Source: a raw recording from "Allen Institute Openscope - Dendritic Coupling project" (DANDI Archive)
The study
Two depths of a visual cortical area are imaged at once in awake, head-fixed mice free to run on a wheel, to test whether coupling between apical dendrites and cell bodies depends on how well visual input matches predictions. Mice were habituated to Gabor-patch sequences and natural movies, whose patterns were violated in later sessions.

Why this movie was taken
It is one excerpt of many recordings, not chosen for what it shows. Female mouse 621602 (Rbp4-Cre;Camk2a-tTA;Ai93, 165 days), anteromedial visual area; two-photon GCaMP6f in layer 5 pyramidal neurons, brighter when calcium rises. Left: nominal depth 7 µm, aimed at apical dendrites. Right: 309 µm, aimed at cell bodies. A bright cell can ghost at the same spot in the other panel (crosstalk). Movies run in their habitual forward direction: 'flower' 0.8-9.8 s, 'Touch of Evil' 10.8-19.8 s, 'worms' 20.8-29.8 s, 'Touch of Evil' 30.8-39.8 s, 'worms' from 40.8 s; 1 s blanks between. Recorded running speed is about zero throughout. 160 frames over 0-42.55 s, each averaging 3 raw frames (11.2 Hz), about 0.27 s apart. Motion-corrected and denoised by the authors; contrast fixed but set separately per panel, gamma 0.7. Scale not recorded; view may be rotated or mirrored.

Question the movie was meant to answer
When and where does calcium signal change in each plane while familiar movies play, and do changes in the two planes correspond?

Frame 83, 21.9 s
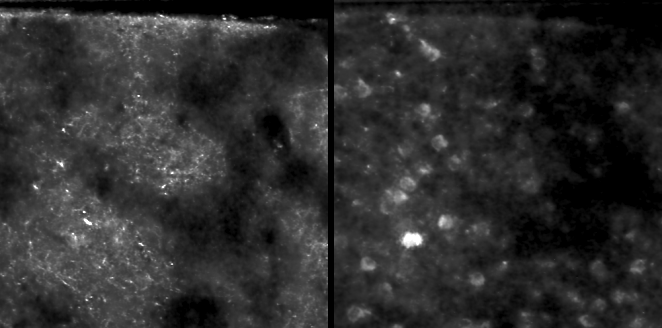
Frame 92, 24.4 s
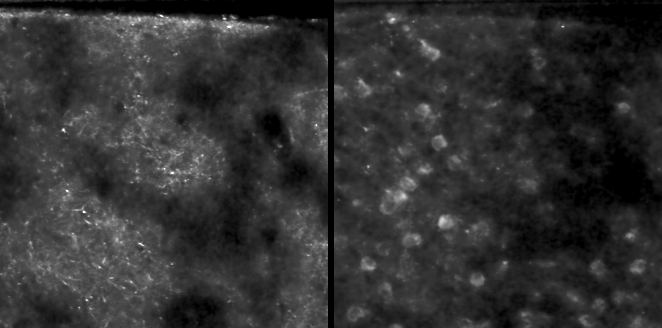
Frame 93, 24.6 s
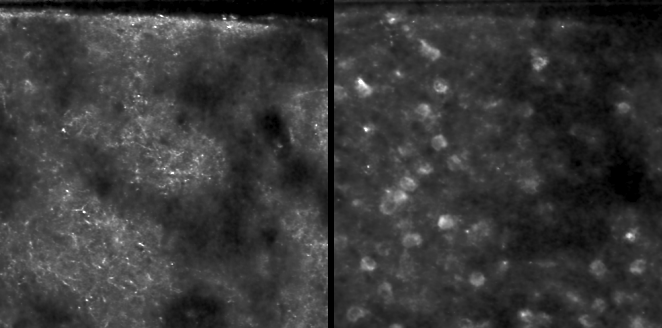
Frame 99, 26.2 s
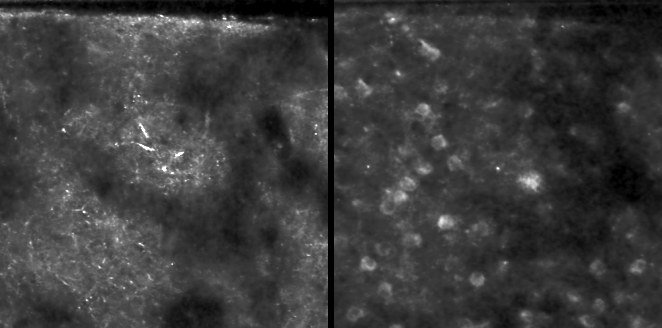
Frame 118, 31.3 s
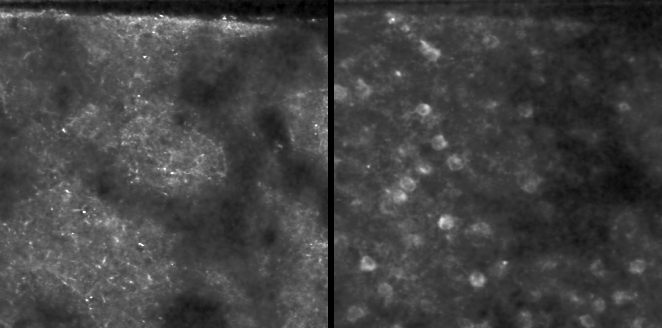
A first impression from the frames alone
One soma and the same three tuft segments flare together three times, but not in the soma's weak event. Seen: the soma flares strongly at about 21.9, 39.9 and 42.0 s, and the same three sharp segments rise each time. They did not accompany the soma's weak rise at 2.1 s. They lie away from the soma's own position, so simple ghosting does not explain them. The last event is the most selective, with few other tuft changes. Inference: one neuron whose strong bursts invade its tuft while weak firing does not. Caution: the flaring soma looks broad and two-lobed, so it could be two overlapping cells, and reliably shared input would look the same.

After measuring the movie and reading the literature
One deep cell and three surface branches flare together
In an awake mouse, the same three thin branches near the brain surface lit up in all four strong flares of one deep cell body over two days, and stayed mostly dark in its two weaker flares, though only one of those weaker flares was large enough to be a fair test.

Layer 5 pyramidal cells send a trunk to the brain surface, where it branches into a tuft. In this densely labelled field a cell body is rarely linked to its own branches. The first reader proposed one such link.

What is not tested comes first. No trunk can be traced, spikes were not recorded, and only two 42 s excerpts could be used. Cell identity, bursting and direction of spread are therefore inferred.

What is seen: one soma flares strongly three times and weakly once. Three separated superficial segments light in 3 of 3 strong events and at no other time, and a detector blind to the soma finds them each time. Their summed trace follows this soma at r=0.91, against at most 0.32 for distant circular shifts, and no other of 71 deep peaks exceeds 0.57. The ghost lies elsewhere and drift is negligible.

The same field was filmed the day before. Its single strong event of that soma lights all three segments, making 4 of 4. That moment is crowded, with 38 hotspots, so I checked unrelated hotspots from the main movie: 0 of 50 nearby, and 2 of 112 overall, were as bright. Single-segment shape matching was less convincing.

The second half, that weak firing does not reach the tuft, is less secure. In the main movie's weak event I first found a clear shortfall. With soma rim and segments baselined locally, proportional scaling predicts only 0.027-0.056 against 0.011-0.021 observed, and B exceeds its null. Detection at that level was not demonstrated, so this event is a poor test. The day-before weaker event, at about a third of the strong one, is better: A and B stayed flat where about 0.12 and 0.09 were expected, but C rose to about 0.09 for one frame. So 2 of 3 segments, in 1 fair event, show a disproportionate drop.

Display clipping equalises the strong events, and frame averaging and denoising could hide brief weak tuft rises. Neither would create three segments locked to one soma.

I judge these to be branches of one neuron, with a co-active neighbour the main rival, and a steeper-than-proportional fall in the tuft as likely but not established.

This is ordinary in kind. Francioni et al. (PMC6974354) showed in V1 that tuft branches act together, almost always with the soma, and that about 39% of somatic events, mostly small, do not appear in the tuft. No paper on this dataset was found. What remains new is one candidate matched cell in area AM, followable across two days.

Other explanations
1. Segments belong to another neuron sharing input with this soma: about 18%. For: two of three strong events here, and the one the day before, are busy periods. Against: first event is clean (5 hotspots), 4 of 4 pairing, best of 71 deep peaks, 0 of 50 nearby controls. Cells outside the deep plane cannot be tested.
2. Ghost crosstalk: below 2%; wrong position, sharp shape.
3. Tuft calcium scales proportionally and the weak events merely fall below detection (GCaMP6f nonlinearity, denoising, clipping): about 30%, raised from my earlier 15% because of a check. For: main weak event is a fair test of neither A, B nor C; C responded the day before. Against: A and B flat in the larger, longer weaker event the day before.
4. Two overlapping somata, one causing the weak event: about 8%. Lobes r=0.99, weak footprint matches at 0.83-0.89. Against my reading: right lobe relatively brighter in the weak event (0.29 against 0.22) and a second spatial component carries 11% of variance.
5. Drift: excluded.
DATA HANDLING: clipping hides true strong amplitudes and equalises them, so an apparent all-or-none response cannot be claimed. Averaging of 3 frames and the authors' denoising (method not stated in the record) could shrink a brief weak tuft rise. Down-scaling and excerpting could not create three separated segments time-locked to one soma, but the 42 s excerpts limit the event count.

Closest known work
PMC6974354 (Francioni 2019, opened) is nearest. Same: tuft branches of one layer 5 neuron are highly correlated (mean r about 0.92), tuft events almost always have a somatic partner, about 39% of somatic events do not appear in the tuft and are mostly small; ex vivo, GCaMP6f responses are detected at high but not low firing frequency. Differs: sparsely labelled, V1, identified single neurons; here area AM, dense Rbp4 label, natural movies, pairing inferred from timing. Left as new: one candidate matched cell in AM followed over two days; no new principle.
Beaulieu-Laroche 2019: not found as an open paper, known as cited in PMC6974354.
PMC10860604 (opened, passages): same programme, no soma-tuft pairing within neurons.
PMC10192216 (opened, passages): earlier dataset descriptor; no paired recordings seen in the passages read.
PMC13537764 (not opened, abstract only): frontal L5 tuft against soma encoding.

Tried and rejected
Dropped from my first version: an all-or-none-like rule (clipping equalises the strong events); the statement that day-before silence supports identity (silence is the common state, so it bears only on steepness, given identity); and the claim that the main weak event lies many null SDs below proportional scaling (a check reduces this). Also not used: whole-image correlation map in the day-before movie (null maxima up to 0.82) and generic soma-tuft pair counts, both dominated by shared bursts; pair counts exceeded the shift maximum in 3 of the 4 non-matching movies and not in rec_15983684. Tuft-before-soma timing is not claimed. A check failed on a software argument and was redone as a check.

